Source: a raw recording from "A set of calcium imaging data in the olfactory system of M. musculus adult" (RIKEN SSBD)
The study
In vivo two-photon GCaMP imaging at several stages of the adult mouse olfactory system, comparing activity during nasal airflow (natural breathing, artificial sniffing or continuous flow) and during odors at several dilutions.

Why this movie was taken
It is one trial of a series pairing acetophenone or guaiacol with periodic or continuous airflow. Here the odor is acetophenone 1:100 and the airflow periodic, one artificial sniff per 0.6 s (both inferred, partly from file labels). The signal is from mitral/tufted cells, probably their dendrites in glomeruli (inferred); GCaMP variant unknown. Both panels show the same 509 x 24 µm strip. Top: fluorescence in gray, lightly smoothed. Bottom: dF/F against the mean of 47-52 s, blurred by 4 µm: black no change, red +30%, yellow +80%, white +150% or more, blue -25%, cyan -50%. Detector offset was not subtracted. Frames are 0.106 s apart, each the mean of 3 scans, from 47.0 to 68.8 s of a 76 s recording. Stimulus times are not recorded; odor onset near 54 s is inferred from sampled trials of the series. Motion and bleaching are uncorrected. No structures are labeled.

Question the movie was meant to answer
Does mitral/tufted cell calcium change with periodic airflow and with the odor, and if so where in the strip and when?

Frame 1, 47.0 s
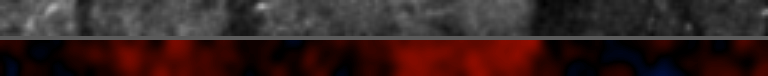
Mitral and tufted cells are the output neurons of the olfactory bulb. Each typically sends one apical dendrite into a single glomerulus, where its tuft receives glutamate from sensory axons sharing one odorant receptor and inhibition from local interneurons. Spikes and synaptic input bring calcium into the dendrites, which GCaMP reports with a lag. In other work, many sensory neurons also respond to air pressure, and airflow activated the axons of about half of the glomeruli (PMC13116878), so airflow alone can drive glomeruli rhythmically. This trial asks how a 0.6 s artificial sniff and then acetophenone shape that output.

The strip probably crosses several glomeruli: finely textured, GCaMP-bright patches, likely dendritic tufts, are separated by darker gaps that could be periglomerular borders or vessels. A long stretch is dim at rest, which may mean low resting calcium or weak labelling and need not mean that tufts are absent.

Before the presumed odor, calcium is already uneven. The half of the long central patch bordering the dim stretch sits roughly 15% above its own 47-52 s mean, rather uniformly and with a sharp edge, as expected if one glomerulus's tufts are active together. The neighbouring patch across the narrow gap is raised more weakly, by about 9%, and in spots; the dim stretch is near baseline, with faint mixed deviations that are probably noise. This may be one phase of an airflow-locked cycle, but a single frame cannot separate that from spontaneous activity.

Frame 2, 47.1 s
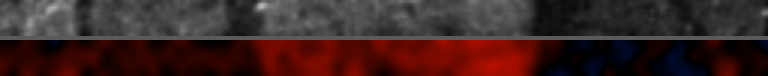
The tufts in the other half of the long central patch have now joined in. Within about 0.1 s their calcium climbs from near baseline to roughly 13% above the mean, ending abruptly at the narrow gap, while the half bordering the dim stretch stays raised and brightens slightly, to about 17%. So broad and bounded a rise suggests many dendrites receiving excitation together, probably a burst of sensory input with mitral/tufted spiking. The staggered timing could mean that the central patch holds two glomeruli with different latencies, or one glomerulus whose tufts are recruited unevenly.

Across the gap, the neighbouring patch loses its stronger spots and drops closer to baseline, so the rise is not shared by the whole strip. The dim stretch shows no clear change, which argues against a global brightness shift, although local tissue motion remains possible. An airflow-locked response would fit, but only its recurrence every 0.6 s would show that.

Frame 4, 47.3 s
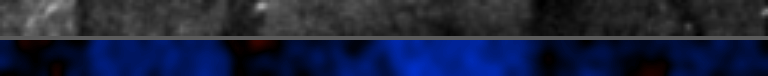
The mitral/tufted tufts now shut down as quickly as they were recruited, probably because the sensory burst ends, local inhibition curbs release and spiking, and calcium is buffered and pumped out. The central half bordering the dim stretch, first to rise, also falls first: near baseline within 0.1 s, then roughly 14% below the mean. The other half stays raised about one frame longer before dipping slightly below. This matching order strengthens the idea of two glomeruli, or two tuft groups, with different latencies.

The neighbouring patch also drops below its mean as a bounded block, before most of the central patch, so it may share the rhythm at an earlier phase. The far patch beyond it, with bright dendrite-like processes, was briefly raised and returns near baseline.

Because the reference mean includes peaks, these lows probably mark troughs and need not mean active inhibition. The fall is fast for GCaMP, and the dim stretch darkens faintly too, so movement may contribute.

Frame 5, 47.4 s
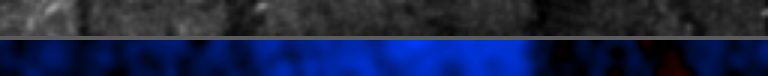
The mitral/tufted tufts of the central patch are settling into a shared calcium trough, probably because sensory drive has paused and calcium clearance now outpaces entry. The half bordering the narrow gap, last to rise, catches up: it goes from slightly below its mean to roughly 15% below within 0.1 s. The half bordering the dim stretch is already low and sinks only a little further, to about 19% below, so its fall is slowing. It still ends sharply at the dim stretch, which stays near baseline with mixed noise, arguing against a general loss of brightness.

The neighbouring patch across the gap instead drifts partway back toward its mean while the centre deepens, which supports its earlier phase, although the change is small. The far patch dips weakly.

Peak to trough in the centre takes about 0.3 s, half of the presumed sniff period. That fits airflow drive, but only a second rise, near 47.7 s, would begin to show a rhythm.

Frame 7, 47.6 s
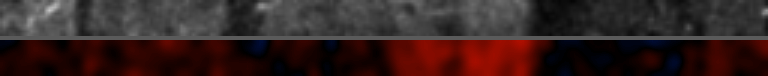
The mitral/tufted tufts are being recruited again, probably by the sensory burst of the next sniff. The neighbouring patch leads, passing from below its mean to roughly 6% above by 47.5 s, which supports its earlier phase, then holds or eases slightly. The central half bordering the dim stretch is back near its mean by then and reaches about 16% above at 47.6 s. The half bordering the gap lags, only now reaching its mean or just above.

This staggered pattern closely matches that at 47.0 s, one presumed sniff earlier, so airflow-locked drive gains support, though one repeat is not yet a rhythm. The repeated order also favours two glomeruli, or tuft groups, with different latencies, perhaps because their sensory axons respond at different sniff phases.

Most of the dim stretch stays mixed around baseline, but the patch at its far end and the far patch rise weakly, so sniff-linked tissue movement may still contribute.

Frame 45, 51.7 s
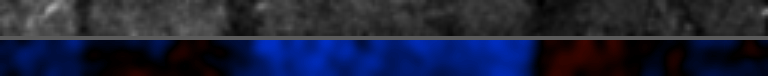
The mitral/tufted tufts are still cycling about four seconds later, with no sustained change of state. The current low across the central patch, about 13% below the mean, is the recovering trough of a cycle that peaked near 51.2-51.3 s. Successive troughs of about -20% in the half bordering the dim stretch fall near 51.0 and 51.6 s, and the whole run has a period of 0.60 s, matching the inferred sniff interval. A trial of the same strip under continuous airflow shows no such rhythm before odor, so airflow-locked drive is now much the better reading than spontaneous activity or movement.

The phase order survives every cycle on average. The neighbouring patch leads, the central half bordering the dim stretch follows about 0.05 s later, and the half bordering the gap another 0.04 s after that. In the latest cycle the neighbour is already back near its mean now, and the half bordering the gap again falls last. Such stable offsets probably reflect receptor-specific sensory timing plus local inhibition.

The half bordering the dim stretch peaks at a steady 14-18% in each sniff, so it does not adapt. The half bordering the gap is less regular, with peaks from 6% to 21%, the largest near 50.7 s, which suggests that its tufts or their input vary from sniff to sniff.

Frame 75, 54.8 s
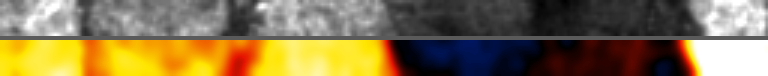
Mitral/tufted tufts in selected glomeruli have switched from sniff cycling to a much larger response, probably to the first effective inhalation of acetophenone. Cycling looked ordinary until then, with a 10-16% central peak near 54.2 s. At 54.6 s the patch at the far end of the dim stretch jumps past +80%, then exceeds +150% by 54.7 s. The far patch, neighbouring patch and central half bordering the gap surge about 0.1 s later, reaching roughly 70-100% by 54.8 s. Stronger receptor activation could explain the lead.

The central half bordering the dim stretch does not join: it is at about -23% at 54.6 s, only slightly below its usual troughs, but it is still at -17% at 54.7 s, when the ordinary cycle would have brought it near its mean. This sharp division strongly supports two glomeruli with different receptor tuning. The delayed recovery suggests brief early suppression; in a continuous-airflow trial, where no sniff trough is present, the same tufts also dip about 14% at odor onset before rising. Lateral inhibition or reduced sensory drive could produce it.

The far end was faint at rest yet evidently holds labelled, odor-responsive tufts. So selective a pattern argues against movement; the rise in the gap may be scattered light.

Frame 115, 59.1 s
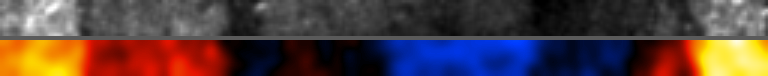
After the first surge, the mitral/tufted tufts have settled into glomerulus-specific odor responses that still follow the 0.6 s cycle. The far end now cycles between about +40% and +110%, and the far patch between +40% and +75%, both smaller with each sniff. The central half bordering the gap gave about 97%, then 38% on the second sniff, and now swings only about 10% either side of its mean. Sensory adaptation or feedback inhibition of axon release could cause such unequal declines.

The central half bordering the dim stretch changed in two steps. After its delayed start it did respond, peaking at about +23% at 55.0 s and +28% at 55.6 s, slightly above its airflow peaks. It then sank sniff by sniff, and now runs from roughly -12% to -27% with half its earlier swing. Even its peaks lie below the mean, so an ordinary trough cannot explain this. Lateral inhibition is plausible, but reduced sensory drive would look the same; in another study, suppressed mitral/tufted calcium nearly always came with reduced glutamate input (PMC8059884). The dim stretch also dips by 5-11%, perhaps a weaker suppression.

A narrow site between the dim stretch and the far end joins late, rising from 55.1 s and reaching 35-50% between 55.7 and 56.9 s. Odor also shifts timing: the suppressed half peaks about 0.15 s later in the sniff than before, reversing its lead over the other half. The neighbouring patch, at +23-39%, peaks when the far patch and far end are lowest.

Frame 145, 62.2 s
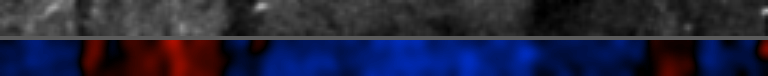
The strong odor drive has now ended, probably because acetophenone has cleared from the nose, and the mitral/tufted tufts are returning unequally toward airflow-driven activity. The far end and the far patch made their last odor-driven peaks at 60.3 s, reached baseline by about 61.0 s, and now sit roughly 5-8% below their means with little clear cycling. A brief after-suppression could explain that small deficit, though slight signal loss is possible.

The central half bordering the dim stretch regains its sniff rhythm: its peaks climb from about -12% near 60 s to -4% at 60.9 s, as the odor drive stops, and to -2% at 62.0 s, with troughs near -24%. So the suppression has eased along with the odor excitation, as either lateral inhibition or reduced sensory drive would predict. Both halves share this cycle, now without measurable stagger.

The neighbouring patch keeps an after-response. It first rises to about +46% at 61.2 s, above its recent odor peaks, just as the strongly driven patches fall silent, which could be release from inhibition or slow clearance of odor from its receptors. It then falls from about +33% to +10% between 61.7 and 62.0 s. The narrow site beside the far end falls similarly after the far end is already low, so it has its own responsive tufts and is not scattered light.

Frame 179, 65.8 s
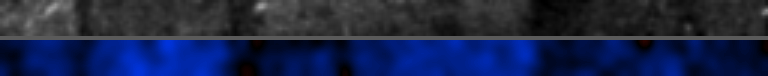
Mitral/tufted output is now largely back to airflow drive, but glomeruli that responded strongly to the odor have not recovered their earlier rhythm. The central patch again completes clear sniff cycles. Its half bordering the dim stretch falls to about -23% at 65.4 s, climbs to just above its mean by 65.6 s and is falling again now. These peaks have crept up from about -3% to +1%, so the odor-linked suppression has lifted further, though they are still well short of the 14-20% reached before odor. The half bordering the gap has recovered more fully, with peaks of about 18% at 64.5 and 65.1 s, although the latest is only 6%. The two halves now rise and fall together, having lost the stagger that separated them before odor.

The neighbouring patch's after-response ended near 62.6 s, and its tufts now stay about 13-18% below their mean with almost no modulation, although they once led the rhythm. The narrow site near the far end also crossed its mean near 62.6 s and now sits about 11% low. Adapted sensory axons, lingering feedback inhibition or intrinsic after-hyperpolarization could cause this. The tissue has not shifted sideways, and uniform signal loss is unlikely because the central peaks recover.

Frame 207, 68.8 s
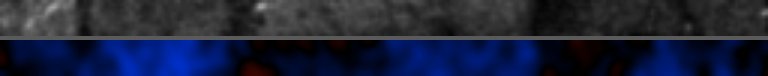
The mitral/tufted tufts of the central patch are under steady sniff drive, but recovery across the strip is incomplete. Both halves reach a trough at 68.4 s, peak at 68.6-68.7 s and are falling again now, one cycle in about 0.6 s. The half bordering the gap reaches roughly +12%, within its pre-odor range. The odor-suppressed half reaches only about +3% after a trough near -24%, and its best recent peak was +7%. The halves remain in step, with no measurable return of their original stagger, so odor-linked effects on timing seem to outlast those on the rhythm itself.

The neighbouring patch still averages about 11% below its mean, some six seconds after its odor response ended, but a weak rhythm has returned: it swings between about -14% and -6% and again leads the centre by about 0.04 s. The narrow site stays about 10% low with no clear modulation. Sensory adaptation or lasting inhibition could hold these levels down; a slow focal shift is possible but would not favour just these sites. The far patch and dim stretch follow the centre weakly, with swings of several percent, perhaps partly through out-of-focus signal.

Airflow thus paces some glomeruli, while the odor excites or suppresses selected ones, with effects that probably outlast it.

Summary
Mitral and tufted cells combine sensory input to their glomerulus with local inhibition, and their GCaMP signal reports the calcium this drives. From 47.0 s the central tufts cycled about 10-20% above and below their mean every 0.60 s, probably because each artificial sniff excited pressure-sensitive axons. The neighbouring patch led, the central half bordering the dim stretch followed about 0.05 s later, and the half bordering the gap another 0.04 s later. At 54.6 s, presumably with the first acetophenone inhalation, tufts at the far end surged, exceeding +150% by 54.7 s. The far patch, neighbouring patch and gap-bordering half followed about 0.1 s later (70-100%). The gap-bordering half lost most of its rise within two sniffs. The other central half recovered late from its trough, peaked at 23-28% at 55.0 and 55.6 s, then became suppressed (about -12% to -27% near 59 s) and delayed by about 0.15 s. A narrow site beside the far end joined from 55.1 s. The far end and far patch declined over successive sniffs and reached baseline by about 61 s, whereas the neighbouring patch rose briefly to +46% at 61.2 s and, like the narrow site, outlasted them until about 62.6 s. By 68.8 s central cycling had returned, less fully in the suppressed half and without the original stagger, while the neighbouring patch stayed low with only a weak rhythm.

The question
The answer is yes to both parts, although stimulus times are still inferred. Calcium cycles at the sniff interval before odor in the central, neighbouring and far patches, and weakly at the far end. Two trials of the same strip with continuous airflow lack this rhythm before odor, so periodic airflow very probably drives it. The odor response is clear in place and time: excitation from 54.6 s, strongest at the far end, with suppression of the central half bordering the dim stretch growing from about 55.8 s and easing from 60.9 s. A repeat trial shows the same sequence, and a guaiacol trial instead drives the dim stretch and neighbouring patch strongly, so the pattern is odor-specific. The cycling during odor is not proof of sniff drive, because it also occurs under continuous airflow, where the odor itself seems to be pulsed. There is no sideways drift, but focus was not tracked. Percentages are approximate because detector offset remains and the display saturates at +150%.

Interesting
1. The far end cycles only about 5% before odor but strongly during it. Its receptor may sense acetophenone but barely respond to pressure. Under continuous airflow the same odor still evokes a 0.6 s cycle there, about half as large, so each pulse of odor is probably enough to drive it. I am fairly confident of this. Truly continuous odor in periodic and in continuous airflow, with axon imaging, would separate odor delivery from airflow.

2. One central half is briefly excited and then suppressed and delayed, while its airflow swing halves. Under continuous airflow it is depressed less, to about -8% on average against roughly -20%, so lost or mistimed airflow drive may be a large part of the effect. Work imaging glutamate and calcium together found suppression mostly inherited from reduced input (PMC8059884), but lateral inhibition is not excluded. I am confident of the suppression, not of the mechanism. Imaging axon release and tuft calcium together, then blocking GABA receptors locally, would separate these.

3. The narrow site and the neighbouring patch outlast the main odor response by about 1.5 s and then sit 10-15% low. The same after-response and later low recur in a repeat trial and under continuous airflow, so I am confident of both. The narrow site could belong to a separate, slower glomerulus; slow odor clearance, release from inhibition or lasting after-suppression could explain the rest. Axon imaging with odor pulses of different lengths would test this. A small spot at the strip's very edge also stays about 10% raised until 65 s, but it did not recur in the repeat trial and may be a positional artefact.

